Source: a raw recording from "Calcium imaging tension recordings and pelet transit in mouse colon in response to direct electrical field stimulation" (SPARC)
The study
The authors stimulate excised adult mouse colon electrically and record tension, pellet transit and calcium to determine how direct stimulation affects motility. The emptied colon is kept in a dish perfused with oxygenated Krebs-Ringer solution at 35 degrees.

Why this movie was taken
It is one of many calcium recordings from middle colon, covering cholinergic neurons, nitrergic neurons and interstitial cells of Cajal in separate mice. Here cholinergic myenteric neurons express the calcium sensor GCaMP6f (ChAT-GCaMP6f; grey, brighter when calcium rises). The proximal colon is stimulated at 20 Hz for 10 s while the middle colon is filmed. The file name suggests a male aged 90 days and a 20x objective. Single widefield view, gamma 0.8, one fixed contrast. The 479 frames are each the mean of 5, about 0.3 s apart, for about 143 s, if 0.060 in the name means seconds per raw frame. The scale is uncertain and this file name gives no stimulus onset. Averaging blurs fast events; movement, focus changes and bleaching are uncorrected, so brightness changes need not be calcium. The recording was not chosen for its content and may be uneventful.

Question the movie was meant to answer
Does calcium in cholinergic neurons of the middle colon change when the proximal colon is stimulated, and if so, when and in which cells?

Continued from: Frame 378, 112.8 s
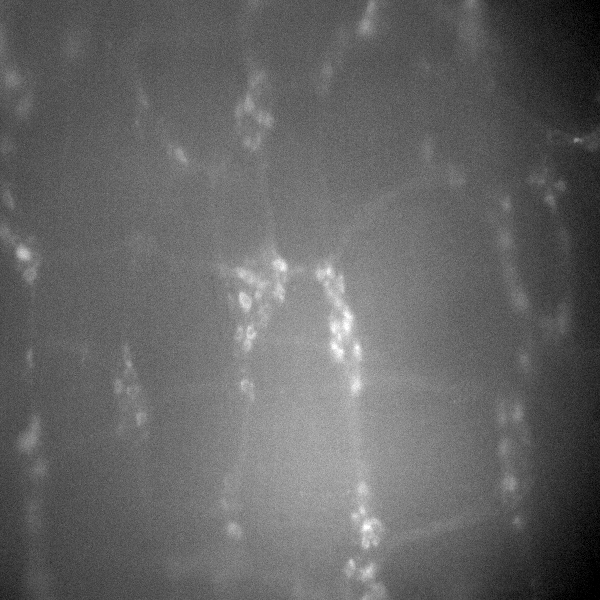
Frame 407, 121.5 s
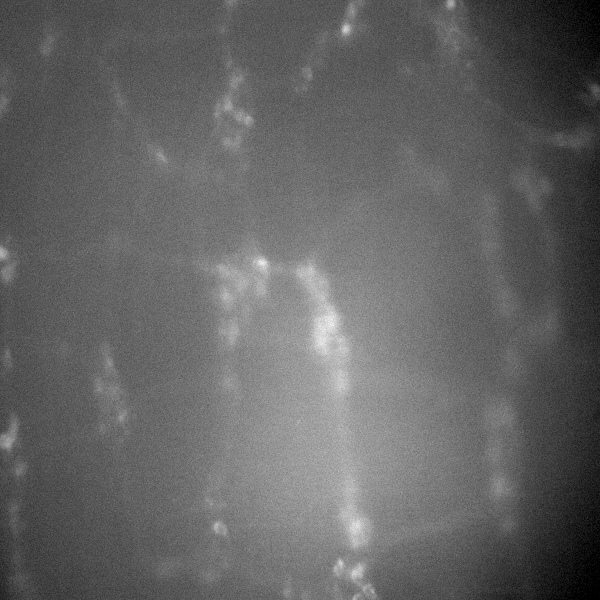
One cholinergic neuron fires twice in a small ganglion at the top of the looped strands, on the flank beyond the central ganglia. Its soma is no brighter than its neighbours at 115.8 s, flares at 116.2 s, fades, flares more strongly at 117.4 s, and is back near their level by 118.6 s. The cells beside it barely change, so two short spike bursts about 1.2 s apart explain this better than focus. It lies at the same place as the soma that fired at 52 s, but now there is no jolt beforehand, only a slow reversal of wall drift, so a strong pull is not needed for it to fire. In the lower ganglion, the small soma that was active during the shared episode flashes once at 115.3 s, for under a second.

The wall slides about one and a half soma widths across the chains while these spread by only 1–2%, as slow tone or relaxation outside the field would cause. After 120 s it tilts: the central ganglia lose their rings together while the lowest somata sharpen. That group dimming is defocus, and it could hide small calcium changes. No coordinated response appears.

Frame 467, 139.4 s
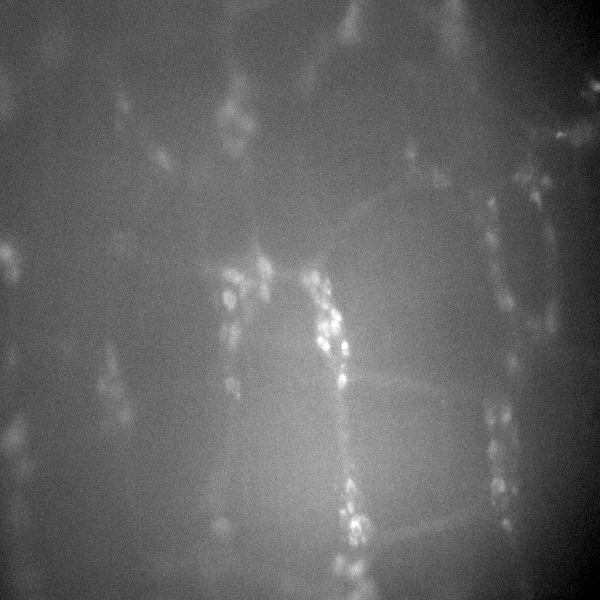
Cholinergic neurons fire one after another in the central chain and the far flank, and then one fires in the sparse chain. The large edge soma of the lower ganglion bursts again from 125.7 to about 128 s. A soma at the connecting-strand end of the central ganglion follows, rising at 127.8 s and peaking at 128.7 s. A cell beside the arching strand lights up at 129.6 s, a soma at the lower end of the far chain at 130.2 s, and the small soma of the lower ganglion at 130.5 s, pulsing until 133.5 s. Neighbours do not share these changes, so spike bursts explain them better than focus. Strands connect several of these sites, so relay is possible, but the lags of 0.3 to about 2 s are long for single synapses, and chance or slow common drive would also fit. From 136.5 s the neuron of the sparse chain fires a train of pulses, weakening by 139.4 s.

The wall slides about one and a half soma widths across the chains and then returns most of the way, with spacing nearly constant. It also rocks: the upper ganglion sharpens at 133.4 s while the far flank blurs, then both reverse, consistent with weak muscle tone fluctuating outside the field. The central ganglia recover their rings by 124.5 s, confirming that their earlier dimming was defocus. Firing stays limited to a few cells at a time, without a shared onset.

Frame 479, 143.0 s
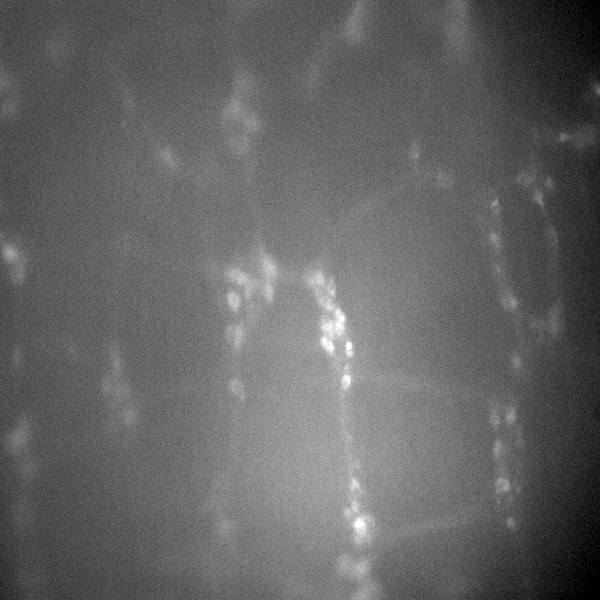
The cholinergic neuron in the sparse chain beside the upper ganglion ends its train of discharges. Its soma is nearly back to baseline at 139.5 s, gives one last weaker pulse at 140.1 s and stays faint from 141.0 s to the end. The next cell along the strand does not pulse with it, so calcium explains this better than focus. It lies at the same place as the neuron active at 25–28 and 88–93 s. This cell therefore fires in intermittent clusters, without needing the stimulus.

In the lower central ganglion, one soma turns from a ring into a compact bright body by 143.0 s, but that ganglion also softens, so a calcium rise is only possible. The wall creeps less than half a soma width across the chains, with spacing unchanged, suggesting low residual tone or drift.

As the recording ends, activity remains brief, selective and scattered, as it was at the start. The episode at about 37–49 s stands apart: it alone begins almost together in several ganglia and lasts about as long as the stimulus train. It is therefore the probable response to proximal stimulation, although no stimulus marker appears in the frames.

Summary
Cholinergic myenteric neurons sit in ganglia joined by axon strands. Firing admits calcium, reported by GCaMP6f, and their acetylcholine excites muscle or other neurons. Over 143 s most somata stayed ring-like, and two patterns appeared. Scattered bursts of about 1–5 s ran throughout, from 10 s onward, in single cells or small groups such as four cells at 67–68 s. One shared episode began at about 36.8 s: within roughly a second at least seven somata in both central ganglia, the upper ganglion and the sparse chain switched on. Two in the lower ganglion joined at 41–42.5 s. Several stayed high, then fell together at about 48.5–50 s, the large central soma after about 12 s.

About a second after that end the wall jolted (50.6 s). It was carried some ten soma widths across the chains and stretched 7–10% across them by about 56.6 s, then slowly recoiled. Muscle contracting outside the field probably pulled it. A small pull came at 89.4 s. Many group-wide brightness changes were focus.

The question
Probably yes. Calcium rises together in a subset of cholinergic neurons from about 36.8 to 49 s: the large central soma and a neighbour, two somata at the tip of the opposite ganglion, two in the upper ganglion and one in the sparse chain. No stimulus marker is visible, but the duration is close to the 10 s train, and three other recordings of this protocol, one of cholinergic and two of nitrergic neurons, switch on and off at almost the same frames. The clock is uncertain, so 37 s is a label, not a measured stimulus time. Most visible neurons did not respond, though blur and averaging could hide weak or fast rises. Bursts before and after resemble spontaneous activity.

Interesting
1. The cells start together but differ afterwards: some fall silent by about 42 s, others last to 49 s, and two join 4–6 s late. Direct axonal input may drive the early cells and multi-step or slow synapses the late ones. The timing is fairly certain, the mechanism is not. Repeat with nicotinic or tachykinin-receptor blockers, log the stimulus in the images, and stain the same cells.

2. One large neuron of the lower ganglion bursts at 10.2, 29.0, 41.0, 76.9, 96.1 and 125.7 s, each for about 2–4 s. A sparse-chain neuron fires in clusters near 26, 88–93 and 136–140 s. Intrinsic or network rhythm could explain them. Their recurrence is fairly certain, regularity is not: intervals range from 12 to 36 s. Record longer without stimulation and add synaptic blockade.

3. The pull stretched the wall by 7–10%, yet only one neuron clearly fired, about 1 s after the jolt, and it fired again at 116–117 s without a pull. Colonic mechanosensitive neurons mostly code rapid deformation (PMC3388088), so more were expected. Motion blur may have hidden brief responses. Apply calibrated stretch with a calcium-independent reference fluorophore, with and without muscle paralysis.

